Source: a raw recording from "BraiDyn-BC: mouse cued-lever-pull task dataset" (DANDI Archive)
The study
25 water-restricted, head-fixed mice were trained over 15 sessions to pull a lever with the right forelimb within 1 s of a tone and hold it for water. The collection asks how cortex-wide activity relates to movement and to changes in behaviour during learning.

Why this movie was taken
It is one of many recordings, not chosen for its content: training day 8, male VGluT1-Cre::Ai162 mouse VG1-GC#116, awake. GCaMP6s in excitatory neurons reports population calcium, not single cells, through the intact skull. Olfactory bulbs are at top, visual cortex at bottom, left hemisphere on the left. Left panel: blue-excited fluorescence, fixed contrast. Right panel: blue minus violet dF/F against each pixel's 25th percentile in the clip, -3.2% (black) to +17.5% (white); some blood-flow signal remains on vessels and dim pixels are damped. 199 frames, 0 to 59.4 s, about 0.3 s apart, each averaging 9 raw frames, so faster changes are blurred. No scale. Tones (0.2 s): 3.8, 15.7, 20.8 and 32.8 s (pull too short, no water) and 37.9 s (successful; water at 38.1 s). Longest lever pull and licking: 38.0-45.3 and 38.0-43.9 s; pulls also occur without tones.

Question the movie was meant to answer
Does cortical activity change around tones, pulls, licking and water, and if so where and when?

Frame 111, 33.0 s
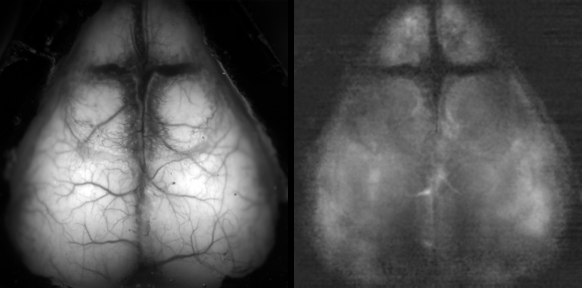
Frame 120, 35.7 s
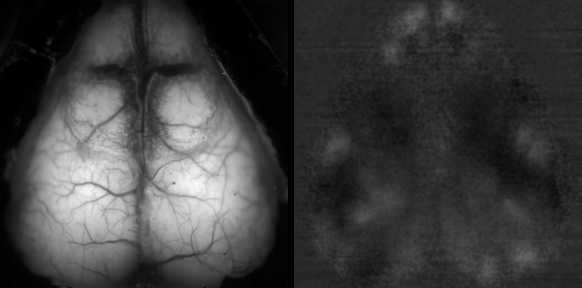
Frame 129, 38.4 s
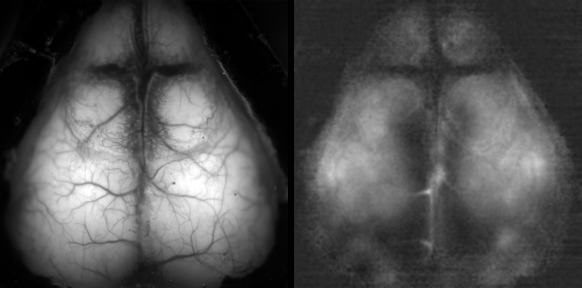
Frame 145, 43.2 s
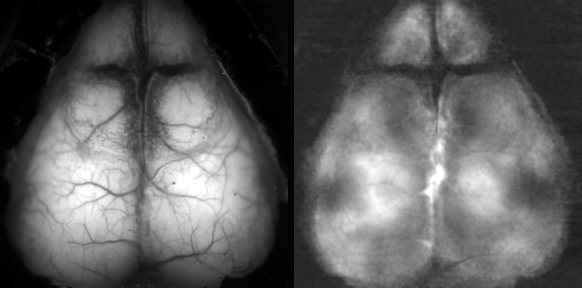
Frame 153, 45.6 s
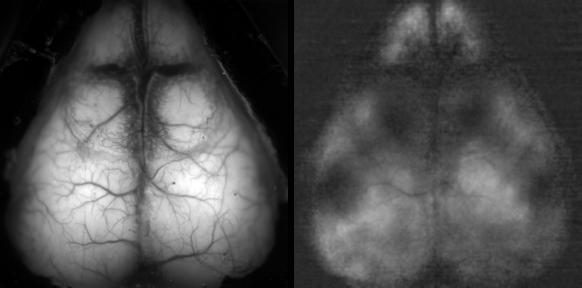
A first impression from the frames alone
Barrel-like patches repeatedly go from selectively dark to selectively active about 1.5-2.5 s later, as in rebound. Frames: the patches are dark at 30.0-30.3, 35.4-35.7, 45.6 and 54.3 s. They are then the most active, or among the most active, cortex near 31.8, 37.2-37.5, 47.7-48.0 and 55.8 s, with faint paired medial frontal patches. At 54.3 s the dark cores sit inside brighter rims, so a uniform loss of drive is a poor explanation. The notes read the active phase as probable whisking. The repeated order also allows disinhibition or rebound after movement-linked suppression, or a biphasic blood signal. Dips near 18.9 s are not followed by a clear barrel state, so the sequence is not obligatory. Inference: limb- or mouth-engaged cortex may actively suppress whisker cortex and release it at rest.

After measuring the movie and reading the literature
Whisker-cortex flashes accompany lever pulls, not rebound
Paired patches in the position of whisker cortex go dark and then bright four times in this one-minute clip, but across six movies bright phases follow dark ones no more often than chance (12 of 43), whereas 35 of 43 fall within a second of the start of a lever pull, so rebound from suppression is not supported, although whisking itself was not measured.

What is there. In this mouse two paired lateral patches, in the position of whisker (barrel) cortex, are dim after bouts of movement and then become the brightest cortex at all four places listed between 30 and 56 s. At 31.8 s they reach 7-10% while the cortex averages 1.4%. The image does not move. The swings are in blue alone, though on the right at 30.0 s about half of the dip is the inferred violet term. Naming the area by position is inference.

What is overstated. The dark phase is only partly selective: at 30.0 and 54.3 s over 40% of the cortex is low, and at 45.9 s the patch is merely less bright than active cortex. Dips at 1.5, 7.2, 12.9 and 51.6 s, left out of the account, lead to no clear bright phase.

Is it rebound? Dips should then predict rises. In this movie they do slightly (p=0.04), but not without the 30 s event. One of five other movies, day 1 of the same mouse, shows it; pooled p=0.17. Bright peaks have a dip 1-3 s earlier in 12 of 43 cases, exactly chance. The pooled test would have found three such pairs per movie 72% of the time and six 97%, so a rare or weak rebound remains possible.

What the bright phase does follow is movement. Of 43 barrel-selective peaks, 35 fall within 1 s of a pull onset, against 18.4 expected; without the two movies that gave the idea, 23 of 28 against 11.7. Limb and visual cortex treated the same way do not show it (8 of 32 and 16 of 32, about 13 expected). Limits: this movie alone gives 4 of 5 (p=0.10); only 35 of 76 onsets carry a peak; and although all ten peaks on day 1 of this mouse precede a pull, 'before' is not established in the held-out movies (13 of 28, p=0.08).

The simplest account is that movement ends, lateral cortex falls to a trough, and whisker cortex becomes active as the animal stirs again, probably whisking. Whisking, cause and mechanism are untested. A blood-flow origin is unlikely as the main cause: the inferred violet signal follows the rise by 0.6-0.9 s.

Source and literature. The dataset paper says nose and forepaws start before the pull but describes no barrel dip or rebound in the passages read. The nearest paper, PMC9671502, shows cortex-wide signals, including a barrel region, ahead of self-initiated pulls. What remains, barrel-selective peaks at pull onset in six short clips, is a new case of a known kind and of modest interest.

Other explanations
1) Active suppression then rebound or disinhibition: about 7%. For: main movie p=0.04 and day 1 p=0.014; cores darker than rims at 54.3 s; depth-rise r=0.31 pooled (n=47); peaks with a prior dip are somewhat taller (z 2.3, n=12, against 1.9, n=31; untested). Against: pooled p=0.17; r falls to 0.20 and 0.02 in the other two trace versions; 31 of 43 peaks have no dip 1-3 s before. The pooled test would detect injected dip-rise pairs of similar size in 72% of runs at three per movie and 97% at six, so a frequent effect is unlikely and a rare or weak one is not excluded.

2) Biphasic blood signal: about 5% as the main cause. Violet was inferred as blue minus corrected from 8-bit panels. Dips and rises exist in blue alone on the left (30.0 s -2.5, 31.8 s +6.1; 35.7 s -2.1, 37.5 s +6.0; 54.3 s -2.7, 55.8 s +3.0). Against my reading: at 30.0 s on the right, about half of the -1.7% dip is the violet term (blue -0.8, violet +0.9). The violet term is up to about one third of the rises; its fall follows blue by 0.6-0.9 s (r about -0.75), as a blood response to neural activity would.

3) Selecting trough-peak pairs in an oscillating signal: sufficient for the order itself; surrogates also rise after dips in most movies.

4) Motion or repeated frames: excluded.

5) Peaks near pulls only because all cortex brightens then: reduced by the regressed trace and the limb and visual controls, not fully excluded.

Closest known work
Nearest: PMC9671502 (opened by keyword). Widefield calcium in self-initiated lever pulls; cortex, with a barrel region among those used, decodes pulls seconds ahead, with an inhibitory phase before pulls, mainly motor and limb cortex. Same: negative and positive signals around pulls, and a warning that repeated pulls enforce oscillations in the neural data. Differs: no barrel-selective patch or rebound claim. Left as new: only that barrel-selective peaks, unlike limb or visual ones, cluster at pull onset in these clips.
PMC8285666 (opened by keyword): whisker stimulus excites wS1 while orofacial cortex is transiently suppressed, causally linked to withholding licks. Same: opposite whisker and orofacial activity. Differs: opposite direction, stimulus-evoked, faster.
PMC10860602 (opened by keyword): wS1 units excited or inhibited at whisking onset. Differs: electrophysiology, no lever.
PMC5196025 (abstract only): wM1 in whisking initiation.
PMC7927912 (title and abstract opening only): nicotinic disinhibition of barrel cortex during active sensing.

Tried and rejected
Surrogate (IAAFT) test of dip-to-rise on raw, cortex-subtracted and cortex-regressed traces: no repeatable excess. Depth predicting rise: r 0.31, 0.20, 0.02 depending on the trace. Alignment to pull end: small late rises in main (about 3 s) and other4 (about 2 s), no common rebound. Single-movie power only 12%, 40%, 48% for 3, 6, 9 injected events, so single-movie nulls are weak; pooled power 72-97%, false-positive rate 5%. 'Heralds the pull': narrowed to 'around pull onset', since the held-out test of 'before' gave p=0.08. ROIs in other mice came from ICA maps; other6 has poor left-right agreement of the cortex-subtracted trace (r=0.09). Averaging and display: 9 raw frames are averaged (0.3 s), which blurs fast order but cannot create swings of 2-10% lasting 1-2 s; the clip-wise 25th-percentile baseline sets what counts as 'below zero', and subtracting the cortex mean can by itself make a patch look dark while other cortex is bright (as at 43.8-45.9 s); one-minute excerpts limit the counts.

